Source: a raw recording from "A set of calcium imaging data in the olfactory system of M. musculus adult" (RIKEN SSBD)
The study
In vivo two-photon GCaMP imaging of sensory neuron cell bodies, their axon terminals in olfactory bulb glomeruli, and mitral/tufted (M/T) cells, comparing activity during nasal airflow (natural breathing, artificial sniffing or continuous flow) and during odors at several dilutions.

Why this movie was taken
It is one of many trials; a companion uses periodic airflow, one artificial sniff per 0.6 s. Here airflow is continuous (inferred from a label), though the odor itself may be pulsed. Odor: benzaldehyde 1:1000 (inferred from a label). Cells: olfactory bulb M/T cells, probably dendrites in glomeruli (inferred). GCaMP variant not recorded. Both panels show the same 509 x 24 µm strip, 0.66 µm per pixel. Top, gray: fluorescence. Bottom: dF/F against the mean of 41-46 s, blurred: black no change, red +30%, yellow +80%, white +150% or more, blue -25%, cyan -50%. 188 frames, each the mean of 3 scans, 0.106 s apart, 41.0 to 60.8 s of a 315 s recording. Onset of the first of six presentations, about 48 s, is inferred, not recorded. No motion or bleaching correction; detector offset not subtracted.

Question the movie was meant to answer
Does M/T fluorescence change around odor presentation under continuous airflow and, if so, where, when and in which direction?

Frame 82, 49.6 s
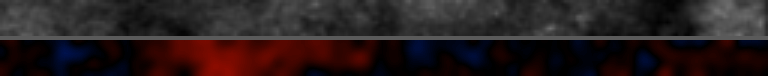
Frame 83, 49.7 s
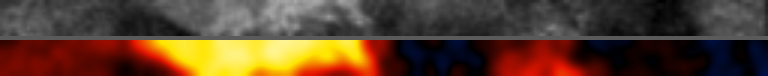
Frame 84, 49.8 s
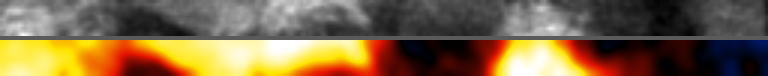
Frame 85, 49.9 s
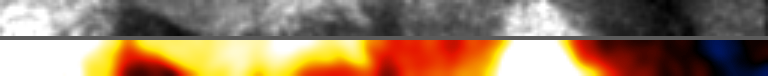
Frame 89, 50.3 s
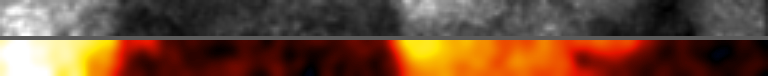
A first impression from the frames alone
The later suppression fills the same footprint as the excitation, but only in this glomerular group. Seen: the region below its mean at 51.4-51.7 s has nearly the same outer borders as the region excited at 49.7-50.5 s. Its deepest part overlaps or adjoins the most strongly excited part, and parts of the lower edge that responded weakly are also largely spared. The far end and core reached equal or higher peaks without a comparable broad dip. Inference: suppression follows the band's own active tufts, favoring intraglomerular feedback, afterhyperpolarization or loss of its own sensory drive over diffuse surround inhibition. Amplitude alone does not set it. The band may simply have more resting drive to lose, consistent with its reported airflow pulsing in the companion trial.

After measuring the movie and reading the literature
After odor excitation, one glomerulus falls below rest
In two recordings of one mouse olfactory bulb field, one odor-excited group of mitral/tufted dendrites drops below rest for about one to two seconds, in the same pattern as its excitation, while four of six other regions clearly show no such dip; what silences it is untested.

The tests that would identify the cause could not be run: no imaging of sensory terminals or glutamate, no odor timing, no other presentations or dilutions. What follows concerns one glomerular band in two trials of one field.

Mitral and tufted cells send a tuft of dendrites into one glomerulus, where fluorescence sums sister cells. Several regions are excited by odor from about 49.6 s; one band about 125 um wide then falls from 0.100 to 0.066 (display units) at 51.4-51.6 s and recovers by about 52.8 s. The dip occupies columns 57-120 and the excitation 59-120; the weakly excited lower edge is spared. Stronger excitation goes with a deeper dip, pixel by pixel (rho -0.85; -0.82 unsmoothed). The companion repeats it: 2 of 2 movies, dip maps rho 0.92.

Is it only this band? None of six other regions dips comparably. I added the band's own fractional dip to each: it would have been seen in four of six in both trials, including the more strongly excited far end and core. It would be hidden in columns 136-162, and in one trial beside the far end. The far end also loses more of its airflow pulsing than the band (0.16-0.44 of normal against 0.57-0.80) and dips weakly in the companion (-2.7 SD), so weaker suppression there is possible.

The inference is weaker. Excitation, airflow pulsing and dip share nearly one map (0.85-0.99). The match says that the same cells were excited and then suppressed, not where suppression came from; inhibition of whole mitral cells would look the same. An equal surround is disfavored by the four testable regions.

More resting drive to lose is partly supported. The companion, with higher resting activity, loses 47-59% against 30-35%, and its sniff-locked pulses nearly vanish before regrowing. Averaged low levels agree (ratio 0.95-1.03), but single-frame minima differ by 13%, and the far-right glomerulus pulses equally without dipping. Resting drive is not sufficient and the common floor is approximate.

Could processing make it? Strips are averages of three scans, excerpted to one of six presentations; averaging blurs timing but cannot create a band-limited, reversible dip visible in ten of ten single frames. Excerpting does limit generality. Motion is under about 0.3 pixel.

The source paper could not be read. The nearest opened paper, PMC8059884, already reports biphasic glomerular signals and suppression matched by reduced glutamate. This is a clear case of a known response type.

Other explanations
1. Lateral inhibition from other glomeruli, about 20%.
For: neighboring columns and the far right are above rest during the dip; the far right peaks at 51.43 s as the band is lowest. Inhibition of whole cells would give the same tuft footprint.
Against: in the companion the far-right peak (50.04 s) precedes the band minimum (50.7 s) by 0.7 s. An equal surround is disfavored: 4 of 4 fully testable regions lack a band-sized dip.

2. Loss of sensory drive (adaptation, receptor inhibition, presynaptic inhibition), about 30%.
For: airflow pulses nearly disappear; PMC8059884 finds suppressed M/T calcium nearly always matched by suppressed glutamate.
Against: PMC3578271 argues inhibited glomerular signals are postsynaptic. Untested here.

3. Afterhyperpolarization, about 15%.
For: the dip follows excitation and scales with it pixel by pixel.
Against: two regions with twice the peak do not dip; the scaling falls to 0.18 with pulse map and brightness fixed, though it stays 0.72 in the companion.

4. Generic footprint: any signal from the same dendrites has the same map, about 85%.
For: excitation maps of the two trials correlate at 0.99, excitation with pulsing 0.93; resting, peak and pulse maps also agree in the far end and columns 136-162 (0.85-0.99). This removes most of the footprint's power to locate a source.

5. Artefact of motion, bleaching, offset, projection or excerpting, under 3%.
Against: reversible, confined to one band, repeated, present in single displayed frames and unsmoothed.

6. Dips hidden by residual excitation.
Tested by adding the band's own fractional dip to each region. Far end goes to -5.7 and -11.8 SD, core -11.4 and -12.8, columns 194-205 -3.5 and -10.2, far right -5.0 and -5.9: a band-sized dip would show. Columns 136-162 stay at +3.8 and +14.3, so a dip there could be hidden; the strip beside the far end reaches only -1.7 in the continuous trial. A full-size hidden dip in the far end is about 10%; a weaker one is not excluded.

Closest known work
NEAREST OPENED: PMC8059884 (passages read): glutamate and calcium imaging on M/T tufts. Same: suppressed and biphasic (excited and suppressed) signals in single glomeruli; biphasic glutamate in 26 of 748 glomerulus-odor pairs; suppressed calcium usually with suppressed glutamate. Differs: no comparison of continuous with periodic airflow and no pixelwise peak-dip map in the passages read. What is left as new is only that the same band dips under both airflow modes, losing more where resting activity is higher, in one field.

PMC3578271 (passages read): odor-inhibited glomerular neuropil and continuously active cells that fall silent, attributed to glomerular circuits. Differs: mainly juxtaglomerular cells, not an excited tuft that then dips.

PMC6597857 (passages read): seeing M/T suppression with GCaMP6f depends on baseline activity; suppression also with clean air. Differs: single cells, 0.25 Hz artificial inhalation.

PMC5179112 (passages read): respiration-driven M/T excitation followed by inhibition; inhibitory glomerular inputs reduce respiratory activity. Differs: spikes, optogenetics, model.

PMC11908152 (passages read): suppression in M/T glomeruli grows with excitation across glomeruli. Differs: concentration series, awake.

PMC6367436 (abstract only): lateral inhibition sparse, from few glomeruli.

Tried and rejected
- Footprint identity as evidence for a local source: rejected as non-diagnostic; excitation, pulsing and dip share one map.
- Amplitude alone: rejected; far end and core peak at twice the band's level without the dip.
- Resting drive alone: rejected; the far-right glomerulus pulses as strongly and does not dip.
- Exact common floor: not supported; 13% difference in single-frame minima, agreement only after averaging.
- My first estimate that a dip was likely hidden in the far end (45%): withdrawn after the injection test.
- Partial correlations as a test of mechanism: 0.18 in one trial, 0.72 in the other, too unstable.
- Motion and bleaching: rejected.
- Dilution and repeat-presentation tests: files not available.

